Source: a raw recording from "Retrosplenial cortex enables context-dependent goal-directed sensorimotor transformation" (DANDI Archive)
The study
Thirsty head-fixed mice learn to lick for water within 1 s of a 3 ms deflection of one whisker, but only while one of two background noises plays; licking after a tone is always rewarded. The authors ask how context changes the flow of cortical activity from sensation to movement.

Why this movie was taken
It is one of many sessions imaging calcium or control fluorescence, not chosen for its content. Awake male mouse RD039; left dorsal cortex through the cleared skull, single cells unresolved. GCaMP6f in layer 2/3 excitatory neurons (line inferred): brighter means more population calcium, but blood volume also alters brightness. One dF/F panel, each pixel's 25th percentile subtracted, black -3.1% to white +4.2%; no haemodynamic, motion or bleaching correction. 200 frames, 0-29.85 s, 0.15 s apart (15 raw frames averaged); 27.8 µm pixels, picture enlarged 2x. Anterior right, lateral up, midline along the bottom; top right corner outside the brain. Approximate positions (x from left, y from top, %): whisker S1 (36,42), whisker S2 (34,26), tongue/jaw S1 (61,41), tongue/jaw M1 (74,52), whisker M1/M2 (70,81), retrosplenial (43,90). Pink noise, whisker rewarded. Whisker deflections at 2.9 s (first lick ~3.2 s, water) and 12.5 s (~13.0 s, water); no-stimulus trial at 22.7 s, no lick response. Other movements unlisted.

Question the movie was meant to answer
Does cortical fluorescence change around whisker deflections, licking and the no-stimulus trial, and if so where and when?

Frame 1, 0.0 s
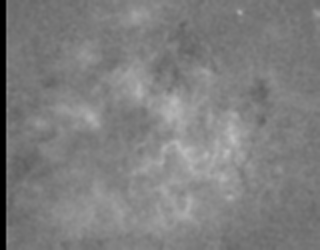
The left dorsal cortex of an awake, thirsty mouse is near its quiet level about 3 s before the first whisker deflection. Its layer 2/3 excitatory neurons carry GCaMP6f, so each pixel pools calcium from many cell bodies, dendrites and axons, through blood that absorbs light.

Whisker input normally travels through brainstem and thalamus to whisker S1 and S2, which project to whisker motor cortex. In trained mice, licking also engages tongue and jaw sensory and motor cortex. Pink noise makes the deflection rewarded here, so the experiment asks whether a brief touch is followed by activity spreading from sensory to motor areas, and what happens on a trial with no stimulus.

At present most of the cortex lies close to its own low baseline, and whisker S1 and S2 do not stand out. Weak patches just behind whisker S1, near tongue/jaw S1 and around tongue/jaw M1 probably reflect ongoing spontaneous activity or small unlisted movements, though one frame cannot tell. The thin, winding, branched lines across central cortex follow surface vessels; there, a change in vessel calibre or slight brain motion is likelier than neuronal calcium, and may also contribute to the neighbouring patches.

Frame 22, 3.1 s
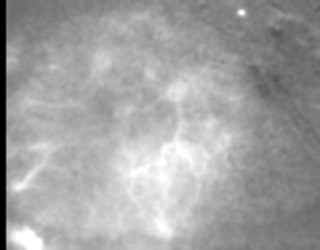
The whisker deflection is followed by a brief, focal sensory response, and within another 0.15 s by a broad rise close to the first lick. Before the touch, patches behind whisker S1 and at tongue/jaw S1 strengthened near 1.1 s and faded by 2.1 s, supporting spontaneous activity or unlisted movement.

At 3.0 s, 0.1-0.25 s after the deflection, a compact focus at whisker S2 gains about 2%, its fastest rise so far, and whisker S1 gains about 1%. In other work with a brief whisker deflection, these two areas respond first and whisker motor cortex follows (PMC8285666). Touch is therefore the likeliest cause here, although one trial cannot prove it.

Cortex medial to S1, probably limb and trunk sensorimotor territory, was already brightening at 2.7-2.85 s, so touch probably did not start it. By 3.1 s it is the strongest area, fitting body movement around the response. Whisker M1/M2 barely stands out, so no spread to motor cortex is clear.

The brain has probably shifted too: vessels sharpen, the posterior midline corner saturates, and anterolateral streaks darken, so some of the broad rise may be motion.

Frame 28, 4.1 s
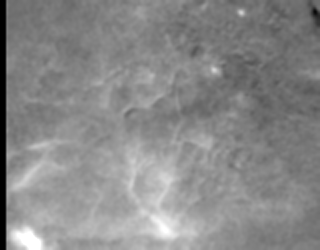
The broad response peaks at about 3.3 s, roughly 0.4 s after the deflection and just after the first lick, then falls over about half a second. The medial, probably limb and trunk, sensorimotor cortex dominates it, saturating at the peak, and a second patch grows beside tongue/jaw S1. Both lie where body and mouth movement would be expected to recruit neurons. The whisker S2 focus of 3.0 s is already fading, whisker S1 is comparatively dim, and whisker M1/M2 gains only diffusely, so a touch-evoked sensory-to-motor sequence remains unproven.

The anterior part and the tongue/jaw patch fade first; by 4.1 s a weaker remnant persists posteromedially and near the midline. The focal rise and fall fit a population calcium transient with GCaMP6f decay. However, a calcium-insensitive GFP mouse doing this task also brightens broadly, by up to about 2%, as it responds, so part of the diffuse rise need not be calcium. Tongue/jaw S1 is now darker than its surroundings, possibly because delayed blood-volume increase absorbs light. Paired bright and dark vessel edges from 3.6 s indicate that the brain has shifted, so local darkening cannot be read as inhibition.

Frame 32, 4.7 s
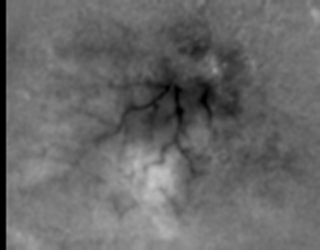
Blood supply now appears to be responding to the activity of about a second earlier. From 4.3 s, cortex around tongue/jaw S1 darkens. By 4.7 s a branching set of surface vessels has turned almost black along its full width, reaching back toward whisker S1 and medially, with hazier darkening in lateral cortex. Whole vessels darkening together fit widening better than the earlier paired edges of brain shift, and calcium-insensitive GFP mice develop a similar dark tree after licking in this task. They are probably middle cerebral artery branches: in other work, active neurons and astrocytes help trigger arteriole dilation within about a second, and added haemoglobin absorbs GCaMP light. The darkening therefore does not show neuronal inhibition, and it could hide calcium signal in both S1 areas.

Medial, probably limb, sensorimotor cortex had faded until 4.35 s but brightens again in a compact patch at 4.5 s, while absorption is rising nearby. This suggests renewed activity, perhaps with movement or drinking. The bright midline corner and sharp posterior streaks disappear by 4.5 s as the brain seems to resettle, so part of the posteromedial remnant at 4.1 s was probably displacement.

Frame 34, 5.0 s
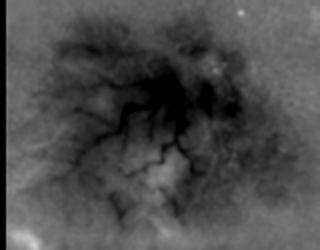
The blood response is now growing quickly across much of the dorsal cortex, about 2 s after the whisker deflection. The surface trunk between whisker S1 and tongue/jaw S1 darkens to the display limit and spreads into a broad patch; over 0.3 s its medial and posterior branches darken, broaden and become visible farther along. Hazy darkening now covers whisker S2 and extends toward tongue/jaw M1, probably as smaller vessels within the tissue also fill. In other work, dilation spreads quickly along artery walls, which could recruit whole branches. Separate vessels near the midline darken too, so arousal or movement may be adding a wider vascular drive.

Medial, probably limb, sensorimotor cortex dims, but stays brighter than its surroundings. Falling calcium and rising haemoglobin absorption could both explain the dimming, so it does not show when activity there ends. The posterior midline corner and nearby streaks brighten again, pointing to renewed brain shift.

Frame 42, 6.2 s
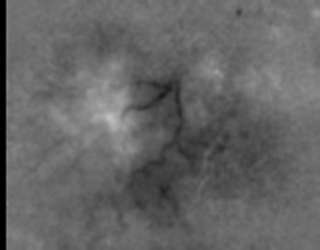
The blood response peaks and then retreats, unmasking or joined by a new rise around whisker S1. Darkening is most extensive near 5.4 s, about 2.5 s after the deflection, when it engulfs the medial, probably limb, sensorimotor cortex that had stayed bright. Vessels then narrow and the tissue recovers, fastest between 5.7 and 6.0 s. This fits arteries returning toward resting calibre and haemoglobin leaving the tissue, a timing similar to brief stimulus-evoked dilation in other work.

Recovery is uneven: medial cortex and tongue/jaw M1 remain darker, and the main arterial branches are still visible as thinner lines. Whisker S1 turns from dark to brighter than its surroundings by 6.2 s, with the rise extending posteriorly and toward S2. Its focal shape and quick growth suggest new calcium activity, perhaps from whisking or contact during drinking. However, falling blood absorption must contribute, and whisker movement is not recorded here. It comes over 3 s after the deflection, too late to be the initial touch response.

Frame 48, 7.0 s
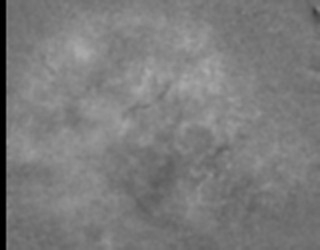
The arteries have nearly finished returning to resting calibre, and whisker S1 has gone through a brief activity episode. The surface branches thin and fade steadily, until only a faint branch toward whisker S1 remains at 7.0 s. A diffuse shadow over the medial, probably limb, sensorimotor cortex outlasts the sharp vessels and weakens mostly after 6.8 s. Blood in capillaries and small veins probably clears more slowly than the arteries constrict, though reduced calcium there could contribute.

The whisker S1 rise holds until about 6.3 s, then shrinks and is nearly gone by 7.0 s. Because nearby blood absorption was still falling, which alone should brighten the tissue, this decay strengthens the case for a calcium transient. Smaller rises appear in posterior, possibly visual, cortex around 6.5–6.6 s and lateral to tongue/jaw S1 from 6.6 s. These separate patches suggest spontaneous activity or unlisted movements rather than an ordered sensory-to-motor sequence.

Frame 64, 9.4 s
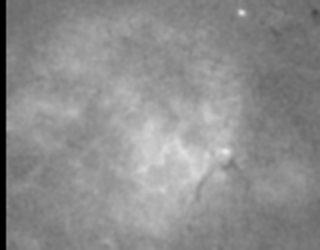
With no stimulus, the cortex produces its own brief activity episodes while the arteries return to their starting state. By 7.5 s, posterior, probably visual, cortex and cortex lateral to tongue/jaw S1 brighten together. The posterior rise fades by 7.8 s as tongue/jaw S1 and a patch near retrosplenial cortex brighten, then returns focally at 8.2 s. Such rapid, patchy changes fit spontaneous calcium transients or unlisted movements. At 8.7 s a hazy dip behind whisker S1 lasts under about 0.8 s and shows no vessel outline; it may be a lull in population firing, though blood is not excluded.

Medial surface branches reverse contrast, becoming bright lines from about 7.2 s. They were equally bright before the first deflection, because each pixel's baseline includes dilated periods, so they have probably returned to resting calibre rather than narrowed beyond it. By 9.4 s the surrounding medial, probably limb, sensorimotor cortex brightens diffusely while the vessel lines do not brighten further, so calcium is likelier than falling blood volume. Nearby dark lines beside bright edges suggest lasting brain displacement.

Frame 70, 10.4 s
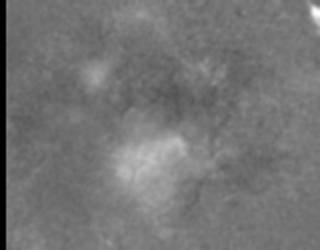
Without any whisker deflection, the medial, probably limb and trunk, sensorimotor cortex produces a strong activity episode resembling the response at 3.3 s. It rises from 9.4 s, reaches the display limit by 9.6–9.8 s, and fades over about half a second, anterior parts first, consistent with a population calcium transient and GCaMP6f decay.

The posterior midline corner and streaks brighten at 9.6–9.8 s and vanish by 9.9 s, suggesting brief brain shift, perhaps with an unlisted body movement. The medial patch outlasts this shift, which favours calcium. The repeat weakens a purely touch-evoked reading of the earlier medial response and favours movement or arousal.

By 10.2 s a small separate patch appears just behind whisker S2, probably local activity. Cortex between whisker S1 and tongue/jaw S1 darkens by 10.4 s, where the earlier arterial response emerged; renewed dilation may be beginning, but no vessel is clearly outlined yet.

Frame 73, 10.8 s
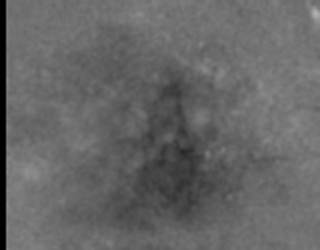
A blood response now overtakes the medial, probably limb and trunk, sensorimotor cortex as its calcium episode ends, confirming the renewed dilation suspected at 10.4 s. By 10.5 s the rise has shrunk to two remnants, one posterior and one next to tongue/jaw S1. By 10.7 s only a faint trace of the second remains, and the patch behind whisker S2 has gone too. The surface trunk between whisker S1 and tongue/jaw S1 then darkens along its length. Dark tissue deepens quickly around its medial branches by 10.8 s, with a weaker haze near whisker S2.

This comes about 1 s after the activity peak, close to the delay after the 3.3 s peak, but with no deflection. Activity, movement or arousal can therefore probably drive the dilation without whisker touch.

Medial tissue darkens sooner than last time, probably because less lingering calcium signal offsets absorption. A lull in firing could add to it, and inhibition cannot be inferred.

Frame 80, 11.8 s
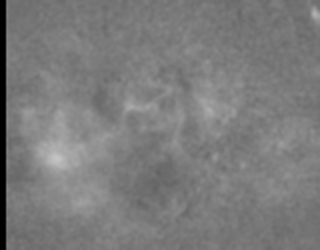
The cortex passes through a deep, brief trough and then starts patchy activity again, all before the second deflection. By 11.1 s the darkening has spread from medial, probably limb, sensorimotor cortex across whisker S1 and posteriorly, losing most of its vessel outline. It then lifts quickly, largely by 11.6 s, leaving a weak medial shadow.

Medial arterial branches are darkest against their surroundings near 10.95 s and recover by about 11.5 s, so a modest dilation, with about half the swing seen after the first deflection, accompanies the trough. Blood in the tissue can also darken it diffusely: GFP mice show similar haze with little vessel outline. The recovery is nevertheless faster than after the 5.4 s peak, so a shared lull in excitatory firing, with GCaMP6f calcium falling, may add to it. By 11.8 s the branch near whisker S1 is clearly bright again, suggesting that this artery is back at resting calibre.

Small posterolateral patches appear at 11.1 s and weaken. A patch beside tongue/jaw S1 follows at 11.6 s, then posterior, probably visual, cortex grows through 11.8 s. These fit spontaneous activity or unlisted movement.

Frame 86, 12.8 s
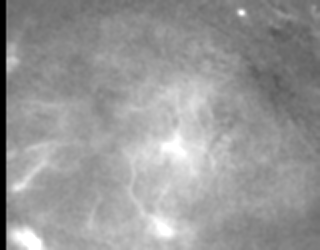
The medial, probably limb and trunk, sensorimotor cortex becomes active before the second touch, whisker S1 then brightens weakly, and a broader rise follows. The medial patch flickers on at 12.0 s, strengthens at 12.3 s and persists through the 12.5 s deflection, so touch cannot have started it. An unlisted movement or spontaneous activity is likelier. Posterior, probably visual, cortex meanwhile fades.

By 12.6 s, small compact rises appear at whisker S1, about 0.8%, and more weakly at whisker S2. Their place and timing fit a touch response, but whisker S1 has changed as fast without touch, so one trial cannot establish it. Tongue/jaw S1 also has a focal rise, though it brightened at 12.0 s too. Whisker M1/M2 shows no distinct rise.

At 12.8 s, just before the recorded lick, the medial patch saturates and most of the cortex brightens. Bright vessel lines, saturated spots along the midline and anterolateral darkening repeat the 3.1 s pattern, suggesting brain shift from body movement starting before the lick. Some of this jump is therefore motion, though the continuing medial patch supports calcium activity.

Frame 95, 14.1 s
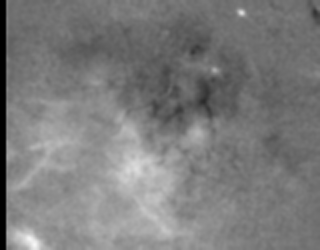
The medial, probably limb and trunk, sensorimotor cortex peaks as the mouse responds, and a blood response then begins. Its already active patch spreads from 12.9 to 13.2 s, around the first lick, and tongue/jaw S1 forms a separate focus by 13.1 s. Frontal cortex anterior to whisker M1/M2 also brightens from about 13.2 s, near the anterolateral motor area. However, GFP mice brighten as much or more there around licking, and other work finds calcium-independent rises in midline and frontal regions (PMC8285666), so movement or blood can explain it. Whisker S1 stays comparatively dim at the lick and whisker M1/M2 shows no distinct focus, so no clear touch-to-motor sequence emerges.

By 13.5 s the anterior part of the medial rise has faded, fitting calcium decay, while brightness gathers toward the midline. Embossed vessels at 13.5–13.7 s show strong brain shift, which resettles by 13.8 s. Small whisker S1/S2 foci and renewed medial brightness at 13.8–13.9 s then suggest activity during drinking.

By 14.1 s the vessels at tongue/jaw S1 darken and haze reaches lateral cortex near S2, about 0.9 s after the peak. The repeated place and delay favour arterial dilation.

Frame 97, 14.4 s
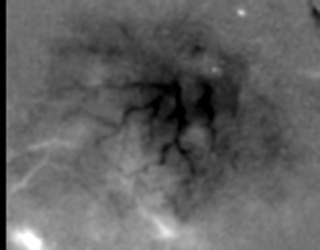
The arteries now dilate strongly, supporting the blood response suspected at 14.1 s. Within 0.3 s, surface branches between whisker S1 and tongue/jaw S1 turn from faint, broken lines into a continuous dark tree, reaching posteriorly across whisker S1 and into medial cortex. Short segments and the anterior branch darken first; the lateral trunk and long posterior branch follow. Dilation may be spreading upstream along artery walls, as in other work, though fading calcium or settling brain shift could affect this order.

Haze deepens around whisker S2 and toward tongue/jaw M1, probably as smaller vessels fill. The same tree darkened about 2 s after the first deflection, so this vascular pattern is reproducible, but both trials included movement and drinking.

The medial, probably limb and trunk, sensorimotor patch and a focus beside tongue/jaw S1 dim. Calcium decay and blood absorption cannot be separated. Brightening midline spots and streaks probably reflect continuing brain shift.

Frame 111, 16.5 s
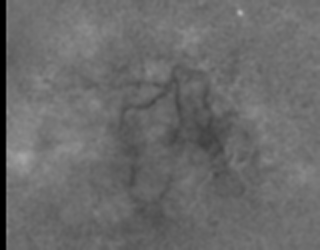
The blood response peaks and then largely reverses. The arterial tree is broadest near 14.7 s, about 2.2 s after the deflection, when its trunks beside tongue/jaw S1 merge into one dark mass. The trunks then narrow, while a medial branch stays dark through 15.8 s, so dilation lasts longer in parts of the tree. Recovery is fastest between 15.8 and 16.2 s. By 16.5 s only thin branches and a shadow near tongue/jaw S1 remain, consistent with arteries approaching resting calibre before all tissue blood clears.

The medial, probably limb and trunk, sensorimotor patch is gone by 15.2 s, as is the brightening at the posterior midline corner, so brain shift probably contributed to its late persistence. Cortex between whisker S1 and tongue/jaw S1 stays less dark throughout, but whisker S1 shows no strong rebound like that at 6.2 s. That rebound is therefore not a fixed consequence of vascular recovery, which favours local activity then. A weak patch in posterior, probably visual, cortex by 16.5 s may be spontaneous activity.

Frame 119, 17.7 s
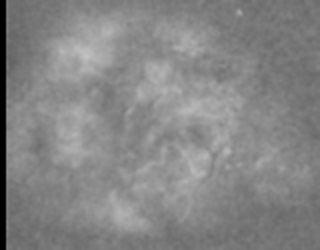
The arteries finish constricting and return toward their starting state, while separate cortical areas begin brief activity episodes without any listed stimulus. The dark branches across whisker S1 fade mostly by 17.0 s. By 17.6-17.7 s, medial branches are bright lines again, though still less bright against the tissue than before the first deflection, so they have probably come back to near resting calibre without overshooting. Branches beside whisker S1 remain slightly dark. Falling blood volume may contribute to the diffuse brightening near tongue/jaw S1 and medially.

Focal patches change too quickly for blood alone. Cortex just anterior to whisker S2 and a medial patch rise by 17.2 s. Posterolateral cortex behind S2, possibly auditory, flares by 17.6 s, then broadens and dims at its centre. A patch near retrosplenial cortex emerges within the last 0.15 s. These fit spontaneous calcium activity or unlisted movement, as at 7.5-8.2 s. Paired vessel edges suggest slight residual brain displacement.

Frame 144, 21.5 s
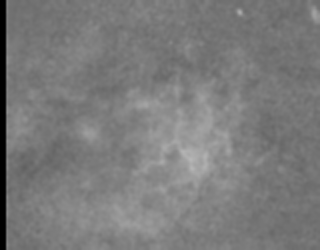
Without any listed stimulus, much of the dorsal cortex becomes active together, then falls quiet before the no-stimulus trial. Tongue/jaw S1 flares briefly at about 18.2 s, and by 18.3 s the separate patches have merged into a broad rise, strongest in medial, probably limb and trunk, sensorimotor cortex. Activity then strengthens in posterior, probably visual, cortex, which dominates by 19.5 s while the medial area stays raised. Most of this is gone by 20.3 s, leaving a posterior remnant that fades by 20.9 s. Such rapid decline fits population calcium, perhaps reflecting arousal or unlisted movement.

No dark arterial tree follows, even 2 s after the peak. The lateral dip at 20.3 s lacks vessel outlines, so it may be reduced firing. Strong dilation is therefore not an inevitable sequel to widespread activity; which areas are active, or accompanying movement, may matter. The posterior midline corner also stays unchanged, so the large brain shift seen around licking is missing here.

Medial branches stay bright, at about the level seen before the first deflection, suggesting arteries near rest. By 21.5 s only a small patch behind whisker S1 is newly active.

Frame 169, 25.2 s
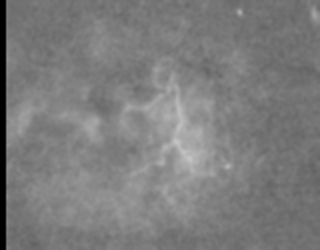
With no deflection and no licking response, the cortex makes only patchy changes around the 22.7 s no-stimulus trial, but whisker S1 is among them. A patch beside whisker S1 and the cortex medial to tongue/jaw M1 brighten by 22.1 s, then weaken by 22.6 s. At 22.9 s a compact focus at whisker S1 gains about 1%, joined by cortex behind it, and spreads toward tongue/jaw S1 by 23.1 s. With no listed touch, it probably reflects spontaneous activity or whisking, and it is as large as the whisker S1 rise after the first deflection. By 23.4 s only a mild, broad haze and posterior patches are present. The saturating medial response and brain shift seen around licking are absent, supporting their link to movement.

Posterior, probably visual, cortex then dips from about 23.9 s, most strongly at 24.3-24.6 s, and is slightly bright by 25.2 s. Compact, without a vessel outline and lifting within about 0.5 s, this fits a lull in firing better than dilation.

The arterial tree that darkened earlier sharpens into bright lines reaching whisker S1. The lines are about as bright as before the first deflection, so these arteries are probably at rest.

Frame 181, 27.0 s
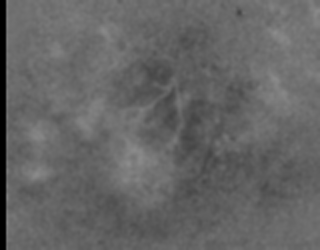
The medial, probably limb and trunk, sensorimotor cortex goes through another strong activity episode, over 3 s after the no-stimulus time and with no listed touch. A rise beside tongue/jaw S1 spreads medially from 25.5 s and becomes broad by 26.1 s. Bright posterior streaks and midline corner appear with it, suggesting brief brain shift and perhaps body movement. By 26.4 s the surroundings have dimmed and activity is concentrated in a compact focus medial to whisker S1, perhaps hindlimb cortex. It persists after the streaks fade, so it is probably calcium, then decays to a faint patch by 27.0 s. Like the 9.6 s episode, this favours movement or arousal over touch.

Tissue around tongue/jaw S1 and toward whisker S1 darkens by 27.0 s. The main arterial branches there remain faintly bright, so reduced firing and falling calcium probably contribute. The medial branches, however, lose all their bright contrast between 26.7 and 27.0 s, as after the 9.6 s episode. They are probably beginning to dilate about a second after the activity, although no dark arterial tree has formed.

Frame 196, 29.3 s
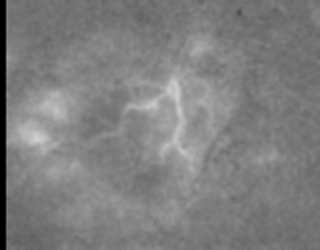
The medial arteries dilate modestly, then posterior cortex passes through a deep lull in activity and rebounds abruptly, with no listed stimulus. The trough around tongue/jaw S1 shifts medially by 27.3 s, and medial branches become dark against the tissue, most at 27.5-27.6 s, before recovering by about 28.3 s. This delay, a little over a second after the medial episode, fits dilation, weaker than after licking.

Posterior, probably visual, cortex darkens from 27.8 s, and by 28.5 s the dip reaches the medial sensorimotor area and the edge of whisker S1. Most lifts within 0.3 s, and by 29.3 s two posterior patches are strongly active, with a smaller one lateral to tongue/jaw S1. During this second trough the arterial branches are brightening and no dark tree forms, so a shared drop in excitatory firing with falling GCaMP6f calcium fits better than dilation. Quiet "down" phases followed by renewed firing are known from resting cortex, but behavioural state is not recorded here.

The arterial tree grows brighter and reaches farther, its lateral branches exceeding their contrast before the first deflection, probably as arteries narrow further. Reduced absorption may add to the diffuse brightening, though not to the fast focal patches.

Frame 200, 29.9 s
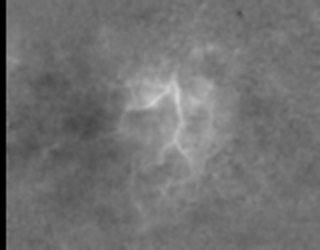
The posterior, probably visual, cortex ends its rebound and falls into another lull as activity rises around tongue/jaw S1. The two posterior patches weaken from 29.4 s, as does the one lateral to tongue/jaw S1, fitting GCaMP6f decay. Tissue on both sides of the arterial trunk brightens by 29.4-29.6 s and stays raised to the end, probably through local calcium activity, with low blood absorption contributing.

Between 29.7 and 29.9 s, cortex behind whisker S1 darkens abruptly, most where it was already dim. No dark vessel appears, so reduced firing fits better than dilation. However, fine medial vessel edges emerge together with it, suggesting slight brain shift, and the movie ends before its persistence can be checked.

Overall, brief whisker S2 and S1 rises follow the first touch and weaker ones the second, but whisker S1 also brightened at 22.9 s without touch. Broad medial responses accompany both licking trials and recur without touch, whereas the no-stimulus trial brings only patchy changes. A sensory response to touch is therefore likely, its spread to motor cortex is not demonstrated, and movement or arousal better explains the medial response.

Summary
Layer 2/3 excitatory neurons across the dorsal cortex produced fast calcium changes, while blood and brain movement altered the same fluorescence. Whisker S2 gained about 2% and whisker S1 about 1% at 3.0 s, just after the first deflection; weaker rises followed the second at 12.6 s. Medial, probably limb and trunk, sensorimotor cortex dominated a broad rise at 3.1-3.3 s, around the first lick, and again at 12.8-13.2 s. It was already rising before both touches, and similar episodes came without listed touch at 9.6-9.8 s and 25.5-26.4 s. Probable arteries between whisker S1 and tongue/jaw S1 darkened after both licking trials, most at 5.4 and 14.7 s, consistent with dilation adding light-absorbing haemoglobin. They largely recovered within about two seconds and returned toward the bright lines seen before the first deflection. Weaker medial dilation followed the two untouched episodes, near 10.9 and 27.5 s. Between trials, patches came and went, including a broad episode at 18.3-19.5 s. Posterior troughs at 24.3-24.6 and 28.5 s probably included reduced firing. By 29.9 s the arterial tree was bright, with cortex behind whisker S1 dim.

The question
Partly answered. Fluorescence changes around both rewarded trials. A focal whisker S2 and S1 rise at 3.0 s, and a weaker one at 12.6 s, fit touch responses. Medial sensorimotor cortex then brightens at 3.1-3.3 and 12.8-13.2 s, with tongue/jaw S1 less strongly. Whisker M1/M2 shows no distinct focus, and the frontal rise at 13.2 s is matched or exceeded in GFP mice, so no touch-to-motor sequence is demonstrated. Dark vessels dominate from 4.3 to 6.2 s and 14.1 to 16.5 s. Around the no-stimulus time, frames from 22.1 to 25.2 s show only patchy changes, including a whisker S1 rise at 22.9 s as large as that after the first touch. Licking, drinking and body movement cannot be separated: brain shift accompanies both responses, a GFP mouse also brightens broadly then, medial episodes recur without touch, and there is one no-stimulus trial.

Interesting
1. A strong dark arterial tree follows both licking trials, a weaker medial one follows the episodes at 9.6 and 26.1 s, and none follows the broad activity at 18.3-19.5 s. Licking, drinking, arousal, or the areas engaged, may determine dilation. The difference is clear here; its cause is uncertain. Image at a haemoglobin-absorbing wavelength alongside calcium, with video and pupil tracking, over many trials.

2. Whisker S1 brightens focally at 6.2 s, over 3 s after touch, and at 22.9 s with no touch; no comparable rise appears at 16.5 s. These may reflect whisking, contact while drinking, or spontaneous activity. Confidence is moderate that calcium contributes, low about the cause. Track whiskers with haemodynamic correction, and trim them in some sessions.

3. Diffuse posterior troughs at 24.3-24.6 and 28.5 s lift within about 0.3-0.6 s while arteries stay relatively bright, and an abrupt rebound follows the second by 29.3 s. Their local changes, about 1.5% in 0.45 s, exceed those in sampled quiet periods of two GFP mice, under 1%. These may be brief "down" phases in firing. Confidence is moderate for reduced activity, low for that state. Record spikes and local field potentials there.

